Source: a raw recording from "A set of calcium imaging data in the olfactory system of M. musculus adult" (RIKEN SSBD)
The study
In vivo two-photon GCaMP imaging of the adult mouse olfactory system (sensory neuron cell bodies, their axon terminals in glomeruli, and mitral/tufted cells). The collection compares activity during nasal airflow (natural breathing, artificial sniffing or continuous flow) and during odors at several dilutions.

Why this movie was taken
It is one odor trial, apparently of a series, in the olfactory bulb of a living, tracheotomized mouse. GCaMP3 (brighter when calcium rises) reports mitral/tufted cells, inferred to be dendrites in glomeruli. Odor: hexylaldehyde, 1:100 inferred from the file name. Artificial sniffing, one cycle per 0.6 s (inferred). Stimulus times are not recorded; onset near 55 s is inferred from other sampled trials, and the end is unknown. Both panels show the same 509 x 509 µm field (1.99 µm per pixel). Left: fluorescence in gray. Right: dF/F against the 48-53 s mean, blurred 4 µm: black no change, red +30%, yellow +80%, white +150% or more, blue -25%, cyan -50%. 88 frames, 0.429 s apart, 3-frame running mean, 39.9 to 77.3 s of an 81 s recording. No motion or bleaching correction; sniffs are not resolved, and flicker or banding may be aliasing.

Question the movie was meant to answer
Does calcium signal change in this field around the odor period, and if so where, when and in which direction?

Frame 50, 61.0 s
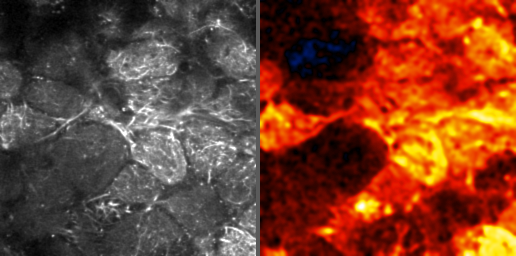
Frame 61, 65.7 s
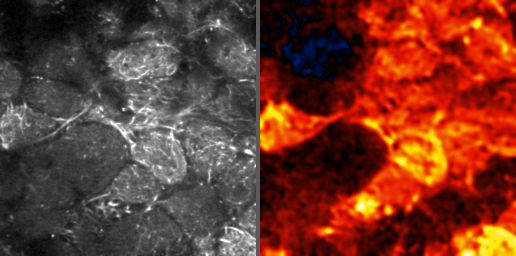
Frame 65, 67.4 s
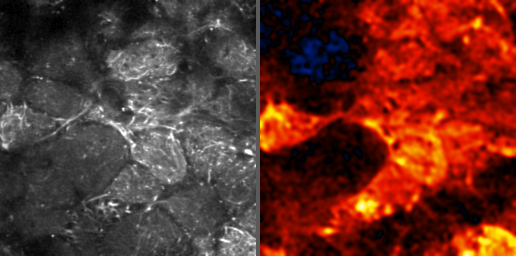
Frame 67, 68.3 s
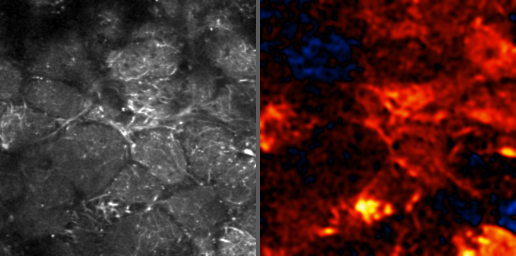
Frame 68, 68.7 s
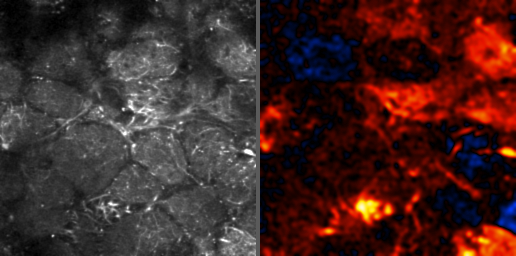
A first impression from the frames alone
The post-odor map is partly the complement of the sustained odor map. Seen: tufts that held their response to 67 s (oval, corner, punctate, large upper) end at or below reference. Two that dropped out early (large lower, right-edge) are on at 77.3 s. The rightward bundle faded during odor and rose at its end. Exceptions are the small glomerulus beneath the oval one (moderately active in both periods), the first responder (off in both) and the left-edge glomerulus. Inference: the network may swap ensembles, through mutual inhibition with release, or because each glomerulus follows its own concentration window.

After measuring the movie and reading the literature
Two odor-silenced glomeruli return seconds after odor
In one mouse smelling one strong odor, two of the three spots in the smell center that flared first and then fell silent came back on about 5 to 8 seconds after the odor apparently ended, in all three trials, so the late map is only weakly the reverse of the earlier one.

The description of individual glomeruli is largely right; the summary 'complement' is overstated, and its cause is untested. Odor timing and concentration were not recorded, and one field, one odor and three repeat trials are all there is.

Seen: I measured dF/F in 24 regions, 16 of them glomerular cores. Eight cores held over 40% of their peak during odor. They fell together at about 68 s, presumably at odor offset. By 74-77 s, 5, 5 and 6 of the 8 (trials 4, 5, 6) were within +0.05 of reference, but only 2-3 were at or below zero. Three of 16 collapsed to under 15% of peak during odor. Two of those three, the large lower and right-edge glomeruli, came back in all three trials, reaching +0.39 and +0.26 by 76.9 s in this movie. A threshold on pixels, without outlines, agrees: 46-70% of dropped-out pixels gained signal against 1-8% of held pixels. Some gains do not fit: the held small glomerulus in two trials, and a bright right spot in all.

The maps as wholes are not inverse: pixel correlation is +0.16 to +0.22, and over cores only -0.33 to -0.46.

Timing argues against a quick swap. The falls are at half by 67.3-68.5 s; the two returns reach half at 74-76 s. In trial 4 the returns are 1.3-1.9 s later while the falls move by 0.10-0.16 s. Slow inhibition is not excluded, and faster release remains possible for the small glomerulus, right spot and bundle.

Inferred: a window of stimulus strength fits best. The three drop-outs have the largest peaks, and they return in the reverse of their onset order, the first responder not returning by the end. Three glomeruli give that order by chance one time in six. Several results count against it. Trial 4 has higher peaks in 11 of 16 cores but not in the drop-outs, and its onsets are not earlier. Scaled to its own peak, large lower is not especially early. Corner is as early and large yet holds.

Running averages and slow GCaMP3 blur onset order but cannot make lags of 5-8 s; motion, repeats and display scaling were checked.

The source paper was not found. PMC13066794, the nearest opened paper, already reports anticorrelated post-odor mitral/tufted activity in mice, and PMC11908152 reports output loss in sensitive glomeruli at high dose. What is left as new is the delayed return of two glomeruli and its trial-to-trial shift. A dilution series with a measured odor trace and a longer recording would decide it.

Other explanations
1. Release from lateral inhibition by the sustained ensemble (the reader's swap), about 25% for the two late returns. For: PMC13066794 favours release for post-odor activity. Against: returns begin about 5-8 s after the falls and shift between trials when the falls hardly do. Slow inhibition or centrifugal feedback is not excluded. For the small glomerulus, bright right spot and bundle, which start to rise within about 1-2 s of the fall, release stays open.
2. Recovery from adaptation with returning tonic airflow input, or intrinsic rebound, about 20%. Plain recovery to baseline does not predict large lower's overshoot to +0.39, but rebound does.
3. Artefact, about 5%. Drift, duplicates and colour scaling were checked. The 3-frame mean (about 1.3 s) and slow GCaMP3 blur onset ranks but cannot create 5-8 s lags. Focus change in depth is not excluded but would not give sharp, glomerulus-shaped rises in three trials.
4. Complement as a general rule: weak; most held glomeruli just return to baseline.

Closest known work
Nearest: PMC13066794 (opened by keyword passages): two-photon imaging of mitral/tufted glomeruli in mice, 5 s odors. ON and OFF patterns nearly mutually exclusive and anticorrelated (median angle 123.8 degrees), lasting seconds; release from inhibition suggested. Same: late map tends against the odor map. Differs: stronger and population-wide; the passages read do not describe delayed, ordered return of leading-edge glomeruli, and say concentration dependence is untested. Left as new: that delayed return in two glomeruli and its shift between trials without a matching shift of the falls.
PMC11908152 (opened by passages): nearly half of mitral/tufted glomeruli in awake mice rise then fall with concentration, more so when sensitive; explained by inhibition. Differs: concentration steps; it says the drop is not rapid adaptation; no post-odor return in passages read.
PMC7198493 (opened by passages): depolarization-induced silencing of mouse receptor neurons, clearest without OMP. Mechanism lead only.
PMC8059884 (opened by passages): suppression in mitral/tufted calcium mirrors glutamate input.
PMC9925048 (opened by passages): locust receptor neurons with offset motif, but inhibited during odor and firing at once on removal.
PMC5890244 (opened by passages): a high-affinity ligand gives an early transient in M72 cells.
PMC5457525 (not opened, abstract): ON and OFF ensembles in insect antennal lobe.
PMC4585128 (not opened, abstract): peripheral habituation after 30 s odor.

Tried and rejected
Whole-field anticorrelation: positive instead. 24-ROI anticorrelation: absent. Held glomeruli ending at or below reference as a rule: only 2-3 of 8 at or below zero. Zero-lag fall-rise pairing: absent. Return size explained by peak alone: r -0.10 to +0.23. Uniformly stronger trial 4: 5 of 16 cores, including all 3 drop-outs, do not peak higher (first responder saturates). Artefacts: drift, duplicates, scaling. Display saturation at +150% makes the first responder's peak a lower bound. Shift surrogates wrap a non-stationary map, so p values are approximate. The printed label in a check says 0.15 for onset; the code used 0.10. A check failed (search limit).

